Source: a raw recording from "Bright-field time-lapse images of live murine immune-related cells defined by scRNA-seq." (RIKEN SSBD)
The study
The depositors filmed single live mouse cells without labels, then isolated each with an automated cell picker and profiled it by single-cell RNA sequencing, which gave its type. One set covers three cell lines (T cell, leukemia, hematopoietic progenitor), the other primary blood cells (CD4+ T, CD8+ T and B cells).

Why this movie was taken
It is one of many recordings linking a cell's bright-field images to its sequencing-defined type; it was not chosen for a particular event. This cell was assigned to the leukemia line; the lines were imaged as a mixture (inferred from the file name). Greyscale transmitted light, Nikon Ti2-E inverted microscope, 20x objective, one focal plane; brightness is optical contrast and depends on focus, not a reporter. 30 frames, 1 min apart, 0 to 29 min, none dropped or averaged. The field is a 32 x 32 µm crop, enlarged 4x from 100 x 100 pixels (0.08 µm per pixel as shown), with fixed contrast. The crop appears re-centred on the cell in each frame (inferred), so travel cannot be read. No treatment, stimulus or control is recorded; medium, temperature and substrate are unknown.

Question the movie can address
What do the cell's outline, surface and internal texture look like over 29 min, and do they change?

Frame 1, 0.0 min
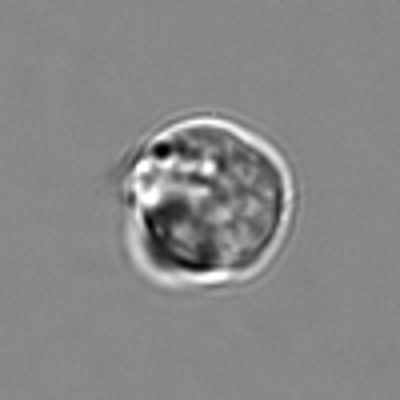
The system is a single mouse leukemia-line cell, a blood-derived cell that normally grows without firm attachment. In such cells a large nucleus fills much of the volume, and a thin shell of cytoplasm holds mitochondria, vesicles and lipid droplets. Under the membrane, an actomyosin cortex sets the shape: its tension rounds the cell, while local weakening or actin assembly lets the surface bulge or ruffle. With no label or stimulus, the movie probes how much an unstimulated cell reshapes its surface and rearranges its contents before sequencing, with contrast coming from refractive index and focus.

At the start the cell is rounded, about 13 µm across, with a continuous edge that suggests an intact membrane; there is no spread lamella, long protrusion or division furrow. It is not perfectly spherical: a broad low bulge with a blurred margin stands out on the side below the granules. Over this bulge lies a dark-bordered, rounded region about 5-6 µm across, which could be an eccentric nucleus, a vacuole or a lobe of the cell lying above or below the focal plane. Strongly refractile bodies, probably vesicles, granules or lipid droplets, cluster beside it and extend inward, while the remaining cytoplasm has a finer mottled texture; no nuclear envelope can be traced. The small irregularities outside the granule-rich edge could be membrane projections or attached debris. One frame cannot show whether this polarity is stable or whether the cell is migrating.

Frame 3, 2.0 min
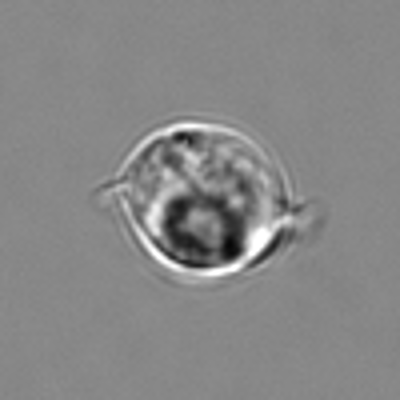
The cell is actively remodelling its surface within single minutes, and its thin membrane appears to the side of or away from the dark-bordered region. By 1 min the cell body tapers into a short, narrow-based projection on the side opposite the original granule cluster, while the blurred bulge over the dark-bordered region is still there. By 2 min two projections, about 2-3 µm long, stand at nearly opposite sides, and the bulge has flattened into a smooth contour. Local actin assembly pushing out small ruffles or folds would explain the projections. Blebs are possible, but these are thin and tapered rather than round. Rolling that brings existing projections into focus, or tips the bulge out of profile, cannot be excluded.

The contents also rearrange: the refractile cluster spreads across the side away from the bulge at 1 min and has faded by 2 min. The dark-bordered region persists and resolves into a ring about 6 µm across, perhaps a nucleus seen end-on, a large vacuole or a rounded lobe of the cell lying above or below the focal plane.

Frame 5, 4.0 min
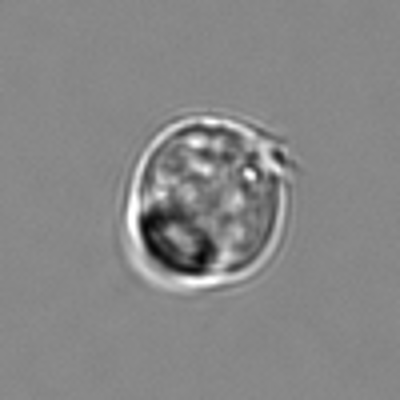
The cell pushes out and takes back a large part of its visible surface in about two minutes, so its cortex is far from static. At 3 min it has lengthened to about 17 µm and become kidney-shaped, with a broad, smooth, nearly granule-free lobe curving around the ring-like body and a smaller lobe on the other side. By 4 min it is compact again, about 13 by 14 µm, with one short folded projection left. Actin-driven pseudopods would explain this, as would pressure-driven lobes where the cortex loosens. Actomyosin contraction probably pulls them in. The smooth, rounded front makes the bleb-like option more likely than at 2 min, though tumbling of a flattened cell could mimic some of the change.

The ring persists, so it is more than a momentary focus effect. At 3 min it has a bright halo like the one around the cell's own edge, and a blurred margin bulges past the outline beside it at both 3 and 4 min. This favours a rounded part of the cell lying above or below the focal plane, though a nucleus or vacuole is not excluded. By 4 min it is a flattened band against the cortex, roughly opposite the projection, which hints at front-rear polarity.

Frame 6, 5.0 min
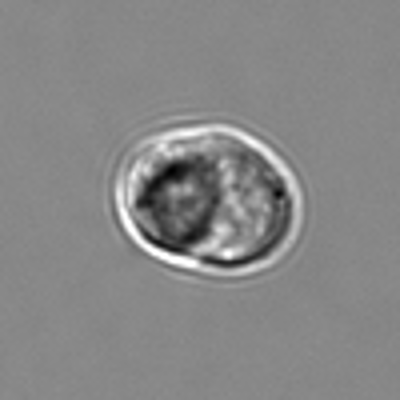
The cell has withdrawn its last projection and stretched into a smooth oval about 15 by 12 µm, having been nearly round a minute ago. Its cortex has probably pulled the fold back in while tension became uneven around the cell. One small dense spot just under the membrane, at the end away from the ring-like body, could be the fold's remnant or simply a granule. The faint dent in the edge beside the ring is too shallow to call a division furrow.

The ring has opened from a flattened band into a rounder profile, about 7 µm across. It has come away from part of the cortex, leaving a granular strip of cytoplasm between them, and the finer refractile material fills the opposite half. Its mottled interior argues against a clear vacuole; a nucleus or an overlying rounded lobe with cytoplasm in the light path would both look like this. Such a fast change in profile probably means it turned or the whole cell rolled. The two-sided layout seen at 4 min survives, with the dark-bordered body at one side and granular cytoplasm at the other, but with no projection left it cannot be called front and rear.

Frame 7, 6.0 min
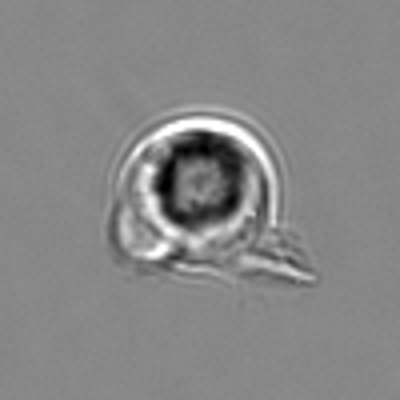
The cell has broken its smooth oval within one minute, rounding most of its body into a dome about 13 µm across and showing thin membrane on one side. There, a sheet or fold runs along the base and ends in a pointed projection reaching about 3-4 µm beyond the body, with fine streaks between it and the cell edge. A rounded lobe about 4 µm wide bulges at the other end of this side. The thin, tapered, streaked form favours an actin-driven ruffle or lamella seen partly edge-on, whereas the lobe could be a bleb or a folded pseudopod. The cell may thus be using both modes, with cortical tension rounding the rest; a trailing tail is also possible, since travel cannot be read.

The ring is now more circular, about 7 µm across, with a bright halo, and sits slightly off-centre on the side away from the thin membrane, much as it lay across from the projection at 4 min. Refraction by a thick, round body is a weak explanation for it, since two rounder cells of the same line filmed in this way show no such ring. A nucleus, or a rounded lobe of the cell pointing toward or away from the viewer, fits better.

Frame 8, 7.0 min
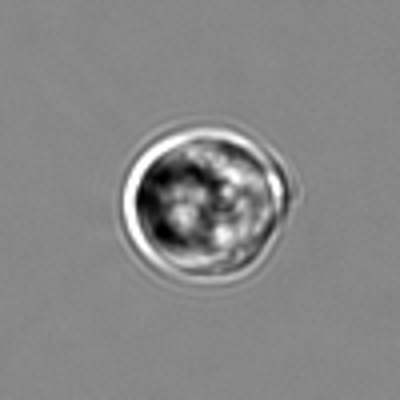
The cell has taken back nearly all of its thin membrane within one minute and rounded up to about 13 by 12.5 µm. The pointed sheet and the rounded lobe seen at 6 min are both gone, leaving only a shallow cap, about 5 µm long and under 1 µm high, against one edge. Actin disassembly in the sheet and contraction of the cortex probably reabsorbed them. The cap could be a folded remnant, or a new low bleb starting; a sheet rotated above or below the focal plane could also seem to vanish.

The layout stays two-sided: bright granules fill the cap side, and the dark-bordered region, about 7 µm across, lies against the opposite cortex. This is the same order as at 6 min, when the thin membrane also stood across from it, so the axis has probably turned with the cell and was not rebuilt. The body is now rounder, yet this region is off-centre and irregular, which again argues against simple lensing. An eccentric nucleus or an overlapping lobe remains plausible; the bright patches within it could be nuclear structure or granules at another height.

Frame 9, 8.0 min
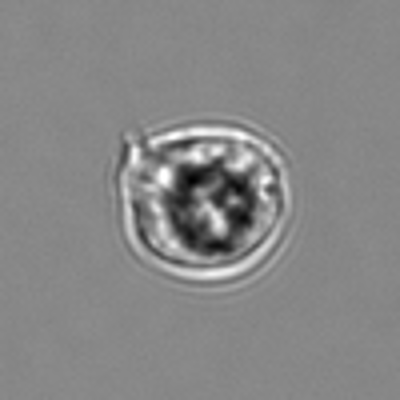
The cell now carries a new narrow projection on nearly the opposite side from its cap of a minute ago, while the body stays about 13 by 12 µm. The projection stands roughly 2 µm beyond the body. Its two ridges interrupt the smooth edge, and faintly streaked, granule-poor cytoplasm lies at its base. This looks more like a small actin-driven fold or ruffle than a round, pressure-driven bleb, though a retracting tail is possible. Since the dark-bordered region has shifted as well, rolling of the whole cell could have carried active membrane round or brought an existing fold into focus.

Inside, that region has moved from the cortex to near the centre. About 7-8 µm across, it is now ringed by granular cytoplasm, thinnest on its lower side. Its coarse, sharply patchy interior could be chromatin in a nucleus, but also granular cytoplasm seen through, or inside, a lobe at another height; one focal plane cannot separate these. Seen almost end-on, the cell hides its two-sided layout, so the apparent loss of granule polarity since 7 min may only be a matter of viewing angle.

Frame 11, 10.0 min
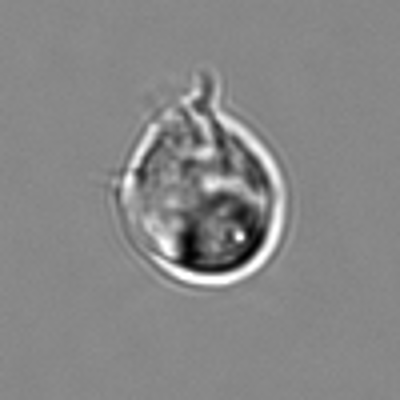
The cell now sustains its surface activity in roughly one region, on the side away from the dark-bordered body, building up the small fold seen at 8 min. By 9 min it has become a frilled tuft of several fingers reaching about 5 µm out, beside a smooth, granule-poor crescent under the neighbouring cortex. By 10 min the tuft has collapsed into one narrow stalk about 3 µm long, and the body has drawn into a teardrop about 14 by 13 µm. Streaks run from the stalk's base into the cell, probably folds converging where actin-rich membrane is gathered in. The stalk sits partway round from the tuft, so either the cell rotated or a neighbouring fold replaced it.

The dark-bordered body, a neat haloed ring near the centre at 9 min, lies against the cortex opposite the stalk at 10 min, still about 6-7 µm across. Its steady size shows one lasting structure seen from changing angles, which fits either a nucleus or a rounded lobe of the cell. The order, round dark body at one end and thin membrane at the other, has now recurred several times. Leukocytes elsewhere carry ruffles at the front and a uropod at the rear, but with no travel to read, neither end can be named.

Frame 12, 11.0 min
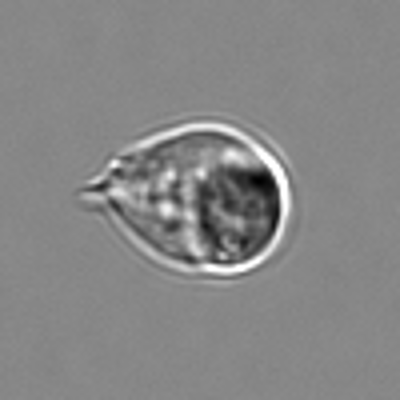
The cell has kept its polarity while its whole axis swung by roughly 80° in a minute. The stalk, the granular cytoplasm and the dark-bordered region have turned together and still lie in line. This points to the cell rotating or turning as a unit, since independent loss and regrowth of the stalk would be unlikely to keep the same order. The body has also drawn out into a sharper teardrop, about 15 by 12 µm plus a stalk of about 2-3 µm, with smooth flanks converging on its base. Actomyosin contraction around the narrow end probably gathers membrane there, although a tether to the substrate could pull the same shape.

The dark-bordered body, still about 6-7 µm across, fills the rounded end, with refractile granules between it and the stalk. If it is the nucleus, the stalk would resemble a uropod, behind which crawling lymphocytes pack organelles. If it is a rounded rear lobe, the stalk would instead be a gathered remnant of the ruffling front. Earlier frames put frilled, changing membrane on the stalk's side, so the second reading is at least as good; travel remains unreadable. The slight edge dent beside the dark border is too shallow to call a furrow.

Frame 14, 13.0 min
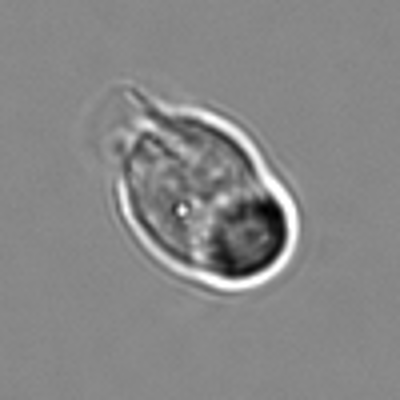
The cell briefly loses its teardrop order and then rebuilds a long axis, with its dark-bordered body emerging as a lobe at one end. By 12 min the stalk is gone, and a smooth, granule-poor lobe has swelled on the side where it stood. The dark-bordered body is a haloed ring set in from a pale, frayed taper, the one time active membrane lies close to it. By 13 min that taper has been taken in, and the cell is about 16-17 by 11 µm, with a spike 3-4 µm long and faint, out-of-focus membrane at the far end. Actin-driven ruffling there, with pressure filling the smooth part, would explain this; tumbling probably contributes.

At 13 min the dark-bordered body, about 6 µm across, fills a smaller rounded lobe below a shallow waist, and its border merges with the lobe's own edge. The ring seen since the start was therefore probably this lobe, viewed partly end-on over or under the body, and the cell has now tipped so that it shows in profile. A nucleus pushed into the lobe, with the cortex gripping beside it, would look similar. With only one such body visible and no deep furrow, division is unlikely.

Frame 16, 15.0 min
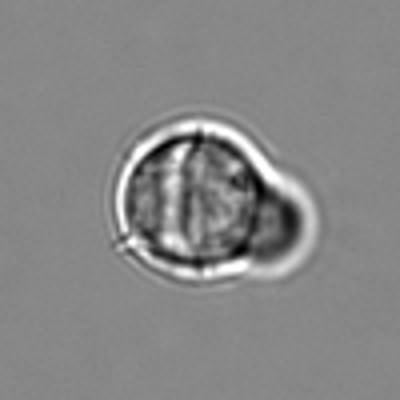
The cell swings its rounded lobe out into full profile while shifting its active surface at the other side again. At 14 min it pushes out a thin-edged, granule-poor cap beside the frilled membrane where the spike had stood. By 15 min it has withdrawn both, leaving a compact body about 12 µm across and a small knob on the edge. Contraction probably pulled this side in.

At 14 min the dark body straddles the cell's edge, with the body's sharp outline crossing it and a blurred rim outside. By 15 min it bulges about 4-5 µm beyond a sharp arc that continues the body's rounded edge. The overlap and the blur place it at another height, so it is probably an existing lobe sliding out from over or under the body; a bleb newly growing past the old cortex is less likely, though it may also be lengthening. Its interior is dark, smooth and defocused, which weakens a nucleus as the source of the dark border.

A straight band now crosses the body, with an adjacent dark line meeting the edge at two opposite marks. It is probably a membrane fold or ridge on the surface; the outline is not pinched there, so a division furrow is unlikely.

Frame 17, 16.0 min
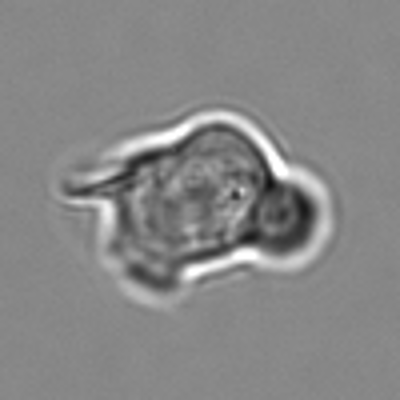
The cell has abandoned its compact shape within a minute, pushing out membrane on the side it had just pulled in while keeping the opposite lobe. It now spans about 21-22 µm, with a tapered spike about 4 µm long, a second, blunt lobe and a smooth, granule-poor shoulder. Actin assembly probably drives the spike; pressure released through weakened cortex could fill the rounded parts.

A dense granule stays beside the far lobe, making wholesale rolling less likely and favouring real reshaping. That lobe still bulges about 5 µm past a persistent neck, and if it is the same structure as the dark-bordered ring, it has lasted since the start. This is far too long for a brief bleb; a sustained pseudopod or uropod-like lobe fits better. Its inner ring and dark spot could be a vesicle or focus.

The straight band is gone, which supports a transient fold and argues against a furrow. The projected area has grown by about a third, and finer granules show in softer contrast, suggesting the body has flattened, though the broader, more defocused edge may contribute; no nuclear border is clear.

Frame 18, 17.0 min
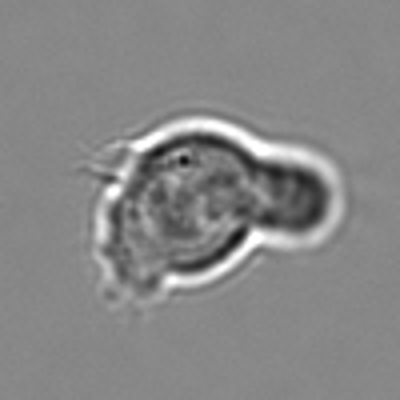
The cell consolidates into one long axis, pulling in most of the membrane it threw out a minute ago while extending its persistent lobe to about 6 µm. Actomyosin contraction has probably rounded the body to about 12 µm and could be driving cytoplasm into the lobe, which is now nearly cylindrical. Granular body cytoplasm runs up to the neck without the sharp arc between them, so the lobe is probably a true extension rather than an overlapping one. A growing pseudopod or a uropod both fit; its inner ring is gone, so that was not a stable vesicle.

At the opposite end, the spike has given way to a few fine filaments, 2-3 µm long, and the blunt lobe to a frilled edge with tiny knobs. These could be retraction fibres from a trailing edge, or filopodia and ruffles at a front, so direction stays unknown.

If the dense granule is the same one, it has moved some 4-5 µm away from the lobe, so it was a poor argument against rolling at 16 min.

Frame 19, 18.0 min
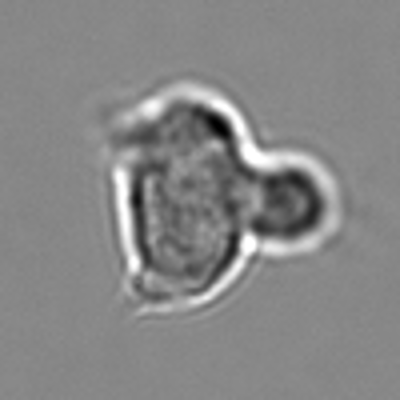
The cell keeps its persistent lobe but reorganises the body behind it, stretching it across the former long axis from about 12 µm to 16-17 µm long and 9-10 µm wide. The frilled edge opposite the lobe has become smooth and straight for about 6-8 µm, between a blurred flap at one end and a thin, tapered sheet at the other. Actin assembly probably pushes out these two corners, while cortical tension pulls the membrane taut between them; adhesion at the corners is possible but cannot be seen.

The lobe has gone from nearly cylindrical to almost spherical, with sharper notches at a neck of similar width. Internal pressure and surface tension could round it this way, keeping a bleb-like contribution open alongside a pseudopod or uropod. Its inner ring returns with the rounder shape, which favours refraction over a vesicle.

The dense granule is no longer distinct. The broader dark patch under the shoulder may be a thick fold, and no nuclear border is clear.

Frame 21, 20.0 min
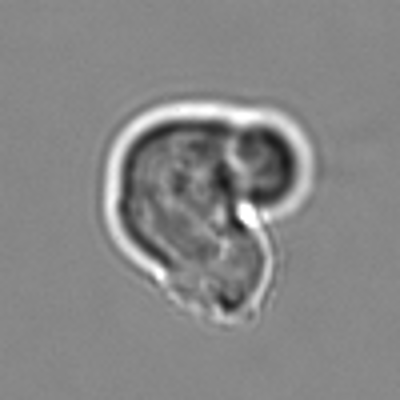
The cell clears its two-cornered edge and concentrates its membrane activity at one end, while keeping the lobe. By 19 min the blurred flap is gone and that side is smooth and rounded. The other corner has gathered into a pointed, folded taper, probably drawn together by cortical contraction. By 20 min the taper has opened into a thin-edged, granule-poor flap about 5-6 µm long with a ragged margin. This favours an actin-driven lamella or ruffle over a smooth bleb, though a fold flattening into view could look similar.

The lobe points outward at 19 min, then sits against the body's shoulder, its notch nearly erased on one side and deepened into a cleft on the other. Lobe and flap both shift the same way round, by roughly 20-40°, so some turning of the whole cell probably adds to real bending. They now lie about at right angles rather than opposite, which weakens a simple front-and-uropod reading. Against that, very faint thin streaks extend outward from the lobe's side at 20 min; they could be retraction fibres or membrane tethers, which would suit a trailing, uropod-like end. The one-sided cleft is also unlike a division furrow closing around the cell.

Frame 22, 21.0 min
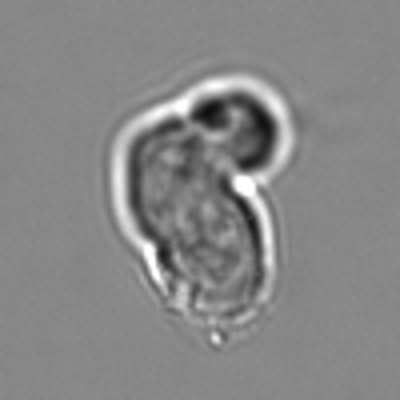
The cell stretches back into one long axis, about 19 µm including the lobe, as its body narrows to about 10-11 µm. The flap that was thin and granule-poor a minute ago is now mostly filled with granular cytoplasm. Its flank has gained a darker inner border, suggesting that it thickened. Contraction of the body sides probably squeezed cytoplasm into membrane that actin had spread. Only a narrow rim remains thin at this end, with streaked folds on one corner and a tiny refractile knob just beyond it, perhaps a filament tip or debris.

The lobe has swung outward from the shoulder and is now about 140° from the flap. Their right-angle arrangement at 20 min was therefore transient, and a front-and-uropod layout is plausible again, though travel cannot be read.

Notches have returned on both sides of the neck, but one is shallow and granular cytoplasm continues across a gap of roughly 5 µm, so this still does not look like a division furrow. The lobe's dark patch and pale arc could be a fold or overlap.

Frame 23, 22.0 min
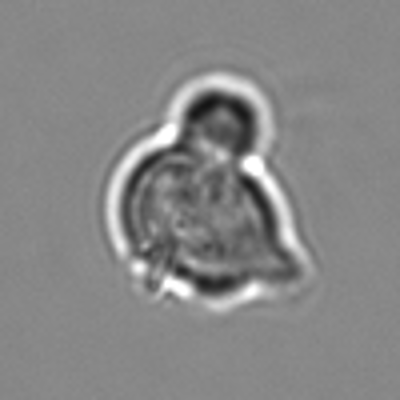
The cell shortens its long axis from about 19 to 16 µm, lobe included, and spreads sideways at the end away from the lobe. The granule-filled flap has been drawn into a broader body about 12-13 µm wide, probably by cortical contraction that pushed cytoplasm outward. A new tapered, granule-poor corner extends about 2-3 µm on one side, while streaked folds persist on the other, so that ruffling site has probably survived. Between them, a low, dark-edged bulge has replaced the thin rim. This recalls the two-cornered edge at 18 min, but the bulge suggests slacker cortex or local pressure rather than membrane pulled taut.

The lobe now stands upright, about 6 µm across, with notches on both sides of a neck still roughly 5 µm wide. It keeps recovering this form as the body reshapes, which favours a maintained extension over a single short-lived bleb. The neck has not clearly narrowed, so division remains unlikely. A curved line inside the rounded flank could be a nuclear margin or an optical fringe.

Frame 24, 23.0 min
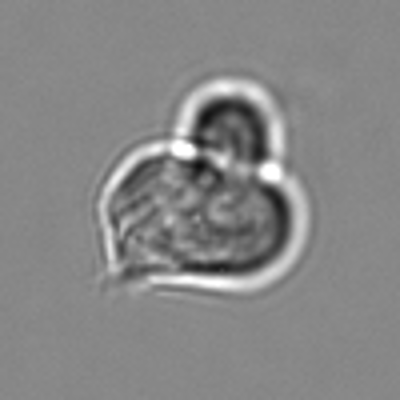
The cell drops the tapered corner it raised a minute ago and gathers its thin membrane at the streaked corner on the other side. The lost corner and the low bulge beside it have become one smooth, rounded shoulder, probably as cortical tension pulled them in and cytoplasm filled the space. At the streaked corner, a thinner, granule-poor wedge now ends in a point with faint wisps beyond it. Parallel streaks run several micrometres into the cell, and one edge is straight, as if membrane were stretched between folds. An actin-driven ruffle fits, as does a retracting, tethered edge. The body is now about 15 µm across and shallower.

The lobe stays upright and about 6 µm wide. A bright line with a dark patch beside it has sharpened across part of its base, but the notches are no closer together, so an overlapping fold is likelier than a division furrow. The curved line in the flank is gone, which favours a fringe over a nuclear margin.

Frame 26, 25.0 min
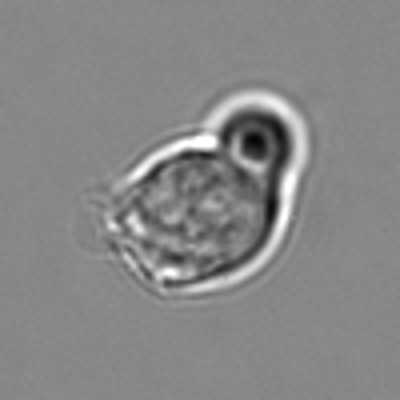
The cell renews a two-ended layout, with its persistent lobe at one end and frilled membrane near the other. By 24 min the streaked corner has been taken in, probably by cortical contraction, leaving a rounded body about 13 µm across and a few tiny knobs opposite the lobe. By 25 min the flanks converge on a blunt, frayed end about 6 µm wide, with wisps beyond it and a straight, folded edge alongside. Ruffling actin or retraction fibres both fit, so which end leads remains unknown.

At the lobe's base, one notch stays sharp while the other opens into a nearly continuous flank. The bright line across the base is gone by 24 min, supporting a transient fold and arguing further against division. The dark spot and pale ring return strongly as the lobe rounds up, again favouring refraction over a vesicle. The fine arc under the lobe at 25 min may be the body's rounded edge overlapping it. No nuclear border is certain.

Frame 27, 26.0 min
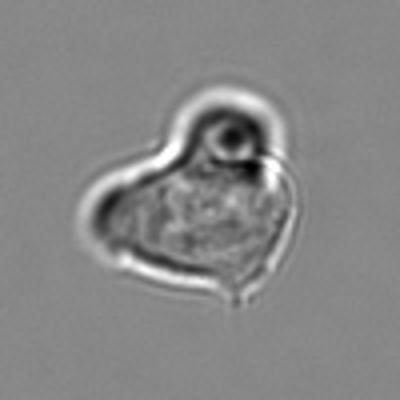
The cell keeps its lobe but switches its thin, active membrane to the other flank within a minute. The frayed end has become a smooth, thick-edged, blunt end, probably as cortical tension took in its folds and cytoplasm filled it. Across the body, a thin-edged, convex flank about 10 µm long now runs from the lobe's base to a tiny tip 1-2 µm long. This could be newly spread, actin-driven lamella with a filopodium or retraction-fibre stub at its end.

The sharp notch beside the lobe has switched sides too, and the tip sits about 130° from the lobe, much as the frayed end did but in the opposite sense. Such a near mirror image makes rolling about the lobe's axis a serious alternative to remodelling.

A dark line and patch again cross part of the lobe's base, but the neck is still at least 5 µm wide, so a recurring fold or overlap remains likelier than a division furrow.

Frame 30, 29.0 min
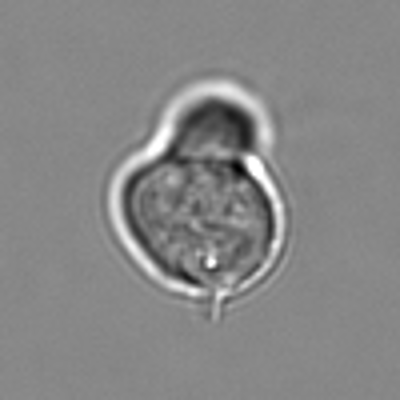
The cell gathers its body into a compact oval but keeps relocating its thin membrane, and ends with lobe, body and a fine stalk in line. At 27 min one flank is frilled and streaked, like an actin-driven ruffle or retracting edge. By 28 min that flank is smooth and a fin about 3 µm long stands on the other side. By 29 min only a straight stalk about 2-3 µm long remains, opposite the lobe. It could be a filopodium, retraction fibre or tether. Rolling about the lobe's axis could explain the side switches, but the changing form suggests real remodelling too. Faint streaks again run outward beside the lobe, most clearly at 28 min, and may be fibres left by a trailing end.

A boundary now spans the lobe's base, separating its smooth interior from granular cytoplasm. An overlapping body edge or granule-excluding cortex fits; the neck is still 5-6 µm wide, so division is not supported. The lobe's ring has vanished again, favouring refraction. A refractile granule shifts toward the stalk, if it is the same one.

Over 29 min the cell thus remodels its thin membrane continually, while one rounded dark body, first a ring over the cell and later the lobe in profile, probably persists throughout.

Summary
This leukemia-line cell keeps its shape in a running contest between cortical tension, which rounds it, and local protrusion, probably driven by actin assembly and internal pressure. No molecule was labelled, so these mechanisms are inferred from form and speed.

The cell began rounded, about 13 µm across, with refractile granules beside a dark-bordered region about 5-7 µm wide. This region can be followed through every frame. Until 12 min it lay within the outline, at the edge or as a haloed ring; at 13-15 min it moved out past the edge and became the rounded lobe seen to the end. The likeliest reading is one lasting lobe, first viewed over or under the body and then in profile once the cell had tipped.

Around it the thin membrane changed from minute to minute. Folds, ruffles, spikes and stalks rose and vanished, mostly on the side away from the dark body or lobe, with an exception at 12 min. At 10-11 min a teardrop with a stalk opposite the dark body turned as a unit. From 16 min the body stretched, spread and recompacted behind the lobe. At 29 min lobe, body and a fine stalk lay in line. The neck stayed about 5-6 µm wide, so division is not supported.

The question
The movie answers the question partly. It clearly shows that outline and surface change, often within a minute: nearly round at 7 min, compact with the lobe showing at 15 min, elongated to about 19 µm at 21 min, and an oval body with lobe and stalk at 29 min. Smooth edges alternate with thin, frilled membrane. Some of the change is the cell turning, which one focal plane cannot fully separate from reshaping.

Internal texture also changes, from bold refractile clusters at 0 and 7 min to finer, more even granularity at 21 and 29 min. Here the answer is weaker: the dark body no longer overlies the cytoplasm, and the edge is more defocused from 16 min, so focus, thickness and rolling alter the same contrast. No nuclear border was certain. Travel, adhesion and cause cannot be read, and one cell cannot represent its type.

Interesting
1. The lobe outlasts every other protrusion, about 15 min in profile and probably the whole 29 min. Ordinary blebs expand in 10-30 s and retract in 1-2 min [PMC4632591], so a simple bleb is unlikely; a uropod, a sustained pseudopod or a stabilized bleb remains. Thin membrane usually lies across from it and faint streaks, perhaps retraction fibres, run out beside it, which favours a uropod. I am confident that it persists, less so of its identity. Labelling F-actin, myosin II, membrane and uropod markers such as ezrin or CD44, with uncropped tracking, would separate these.

2. The cell seems to change from brief, scattered protrusions to a two-ended form around 13-15 min, but its two-sided layout is visible earlier, from about 4 min. The switch may therefore be mostly the axis tipping into the focal plane, perhaps as the cell flattened, with new polarization as the alternative. Migrating T cells elsewhere need microtubules to keep a stable uropod [PMC2808253]. Three-dimensional imaging of membrane, adhesive versus non-adhesive surfaces, and nocodazole, myosin or Arp2/3 inhibition would test both ideas.

3. The dark-bordered ring is easily taken for a nucleus. Its merger with the lobe at 13-15 min, its bright halo and its absence in two rounder cells of the same line argue for an out-of-focus lobe, but the nucleus could lie in or near it. My confidence is moderate. A live DNA dye and organelle dyes with z-stacks would decide.

